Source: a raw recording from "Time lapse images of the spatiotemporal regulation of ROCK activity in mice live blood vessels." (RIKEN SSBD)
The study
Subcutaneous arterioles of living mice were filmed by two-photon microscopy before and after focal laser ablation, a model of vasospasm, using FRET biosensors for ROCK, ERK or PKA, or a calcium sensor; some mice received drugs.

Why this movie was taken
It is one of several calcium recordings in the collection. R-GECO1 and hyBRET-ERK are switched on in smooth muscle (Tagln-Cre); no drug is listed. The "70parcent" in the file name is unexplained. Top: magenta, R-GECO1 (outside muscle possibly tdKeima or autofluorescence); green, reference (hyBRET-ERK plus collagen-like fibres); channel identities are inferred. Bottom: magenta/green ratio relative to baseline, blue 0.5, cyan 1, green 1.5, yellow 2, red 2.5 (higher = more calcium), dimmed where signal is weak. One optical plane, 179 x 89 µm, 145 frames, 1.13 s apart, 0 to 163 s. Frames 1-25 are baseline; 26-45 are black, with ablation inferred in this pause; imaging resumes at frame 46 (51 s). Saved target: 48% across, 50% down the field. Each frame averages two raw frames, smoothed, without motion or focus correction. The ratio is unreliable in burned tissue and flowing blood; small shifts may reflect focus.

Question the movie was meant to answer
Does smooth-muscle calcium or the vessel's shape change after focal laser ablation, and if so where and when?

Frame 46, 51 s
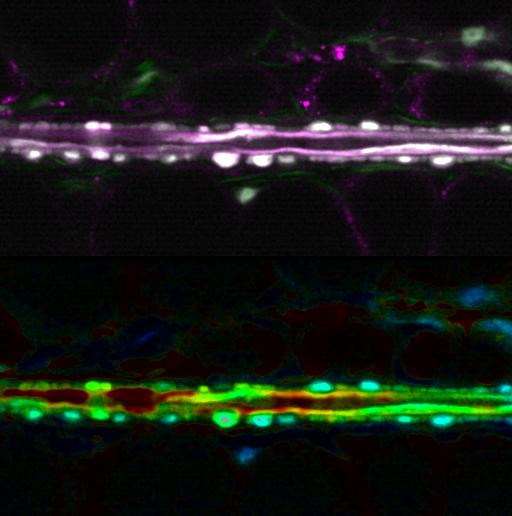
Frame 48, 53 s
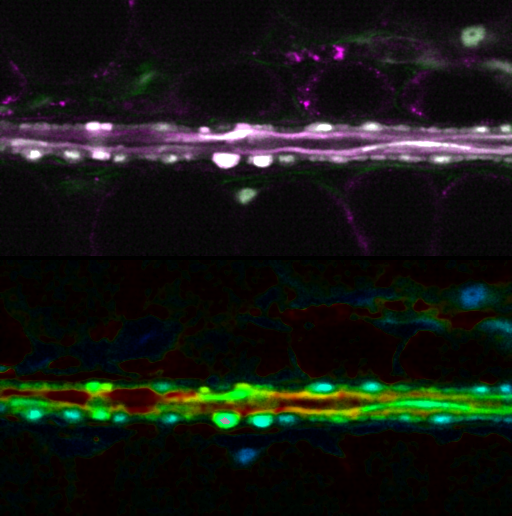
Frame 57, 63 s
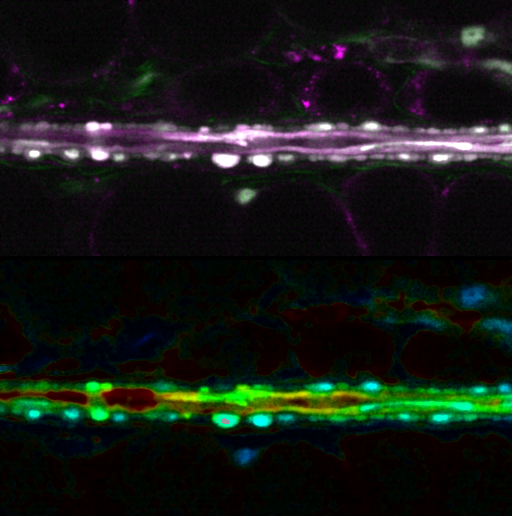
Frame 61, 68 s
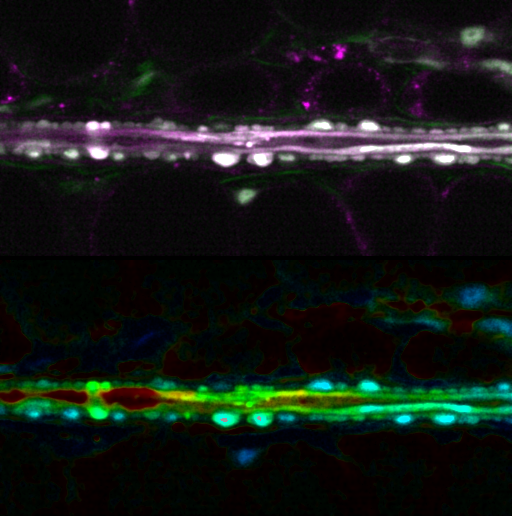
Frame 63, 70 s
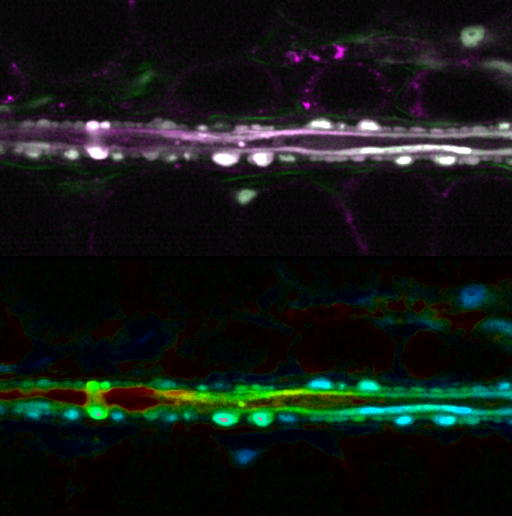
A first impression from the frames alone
Calcium and diameter trace a loop: tight while calcium falls, then wide while calcium is still raised. Frames: from 51 to about 67 s the muscle ratio falls from about 1.6 to 1.35 with almost no widening. From 68 s the lumen widens severalfold while the ratio changes slowly, and it passes resting width near 105 s with the ratio still about 14% above rest. Inference: a given calcium level accompanies different widths at different times. Slow cross-bridge detachment or early ROCK activity, then higher phosphatase activity or pressure re-expansion, would give this loop. It is the part of the response a ROCK sensor could explain, but ROCK is not measured here.

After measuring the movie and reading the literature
Calcium falls first; clamped arteries widen later
In four of four films of laser-injured small mouse arteries, most of the fall in muscle calcium was over before the vessel's fastest widening, and in two of the four that fast widening came as blood visibly began to move again, although what drives it was not tested.

Two limits come first. Pressure and ROCK were not recorded, so no cause is tested. And only recovery was filmed: a single limb, with width and calcium each nearly monotone in time, can neither show nor exclude a loop. The one point off the curve, the baseline, repeats in 0 of 3 siblings and could partly be focus.

What is seen is order. When filming resumes the arteriole is clamped. Over 16 s the muscle ratio falls from about 1.43 to 1.28 while outer width stays at 0.61-0.67 of rest and the lumen is nearly shut. Width then recovers from 10% to 95% between 69 and 90 s, as the ratio goes only from 1.25 to about 1.13. Objects away from the vessel hold a steady ratio in this movie. In 8 of 8 segments from 4 of 4 movies, at least 69% of the ratio fall was over 4 frames before the fastest widening.

Why the delay? A shut lumen cannot narrow further, so width is blind to early calcium. The fast step may then be blood re-entering. In the main movie debris is static to frame 68, swept off at 69-70, and blood cells appear at 72; widening is fastest at 71-72 with ratio changes whose intervals include zero. In sibling 7b a 56 µm stretch inflates over frames 58-61 as far as a closed site. Beyond it the vessel stays narrow for over 20 s near resting calcium, then widens as fast streaks break through at frame 72. That strongest form is 1 of 8 segments.

Evidence against is substantial. Flow return at the fast step is visible in 2 of 4 movies, and an automatic lumen measure agrees cleanly in only 2 of 8 segments. Sibling 5b opens gradually, and there opening time followed peak calcium (6 segments). In the main movie the right side began widening before visible flow while calcium fell. Sibling ratio controls drift. Collapsed stretches in 7b and 1a appear to leave the focal plane, which would exaggerate abruptness. Flow may also follow opening.

I hold closure plus re-pressurisation at 55% for the fast step in these two movies; slow relaxation or ROCK remains a contributor or alternative. Tone-dependent closure and reopening and slow relaxation are known. The nearest paper, on ear arterioles, reports a 0.3 s lag in vasomotion. New, as far as searched, is the calcium-first order in laser spasm. The source paper was not available. Holding perfusion off, or giving fasudil, with calcium, diameter and flow recorded together would decide.

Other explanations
(a) Slow force decay (latch-type) or early ROCK sensitisation, later phosphatase: about 25% as main cause, likely as a contributor. For: 7b right stays narrow with an open lumen at resting ratio over 20 s; gradual opening in 5b; slow relaxation after calcium removal known in skinned muscle. Against: abrupt, spatially coordinated widening in main and 7b. ROCK not measured. (b) Static steep calcium-tone relation with saturation, no lag: about 15%; fits this movie (R2 0.97-0.98) but that fit is nearly guaranteed by monotone time courses; poor for 7b (R2 0.80-0.84). (c) Focus, sampling or single-plane effect: about 5% for the two phases, about 40% for the off-curve baseline and overshoot. (d) Sensor lag: about 2%; it would delay the seen calcium fall, opposite to the order found. (e) Loss of myogenic tone or reactive hyperaemia for the late overshoot: untested, this movie only.

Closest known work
Nearest: PMC4188025 (opened, passages): mouse ear arterioles in vivo, smooth-muscle calcium against diameter; peak calcium is followed about 0.3 s later by the maximum rate of constriction. Same: calcium and width separated in time in a living arteriole. Differs: vasomotion, no injury, no closed lumen. Left as new: calcium mostly recovered before widening in a laser spasm, with the fast step at visible flow return in 2 of 4 movies. Also opened in passages: PMC12941644, review of tone-dependent closing and reopening, no calcium or single-vessel imaging; PMC11007923, slow latch-like relaxation in skinned muscle; PMC7566700, calcium and diameter after seizures, both changed for over an hour; PMC9481242, optogenetic constriction relaxing within 30 s; PMC11548655, calcium activates ROCK in fibroblasts, a lead only.

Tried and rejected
Loop within the filmed response: not shown; one limb only. Global bleaching or channel gain in the main movie: rejected; sibling controls drift, so small ratio differences there were not used and the resting-calcium statement for 7b carries an error of perhaps 10% or more. Sampling depth: rejected as cause of the decay. Fixed local calcium threshold for opening: ratio at half lumen 1.13-1.33 (quartiles) while opening ran right to left (rho -0.79), but the inner layer contaminates some segments; opening time against peak ratio rho 0.36, p 0.08 (main), 0.93, p 0.008 in the 6 segments of 5b that opened, which favours calcium there. Automatic flow measure: inconclusive outside 2 segments. Ratio change across the fast step in 1a left: 4 samples, CI -0.80 to 0.26, uninformative; 1a right -0.055 (-0.068 to -0.008), so calcium did fall slightly. Processing: means of two raw frames and spatial smoothing cannot create a delay of 15 s or more, but blur events to about 1 s. The single optical plane without motion correction could distort widths and the overshoot if a collapsed vessel leaves the plane (muscle bands seen face-on in 7b and 1a before opening), so part of the abruptness may be re-entry into the plane. Fixed contrast clips the brightest pixels, lowering early ratios if anything.

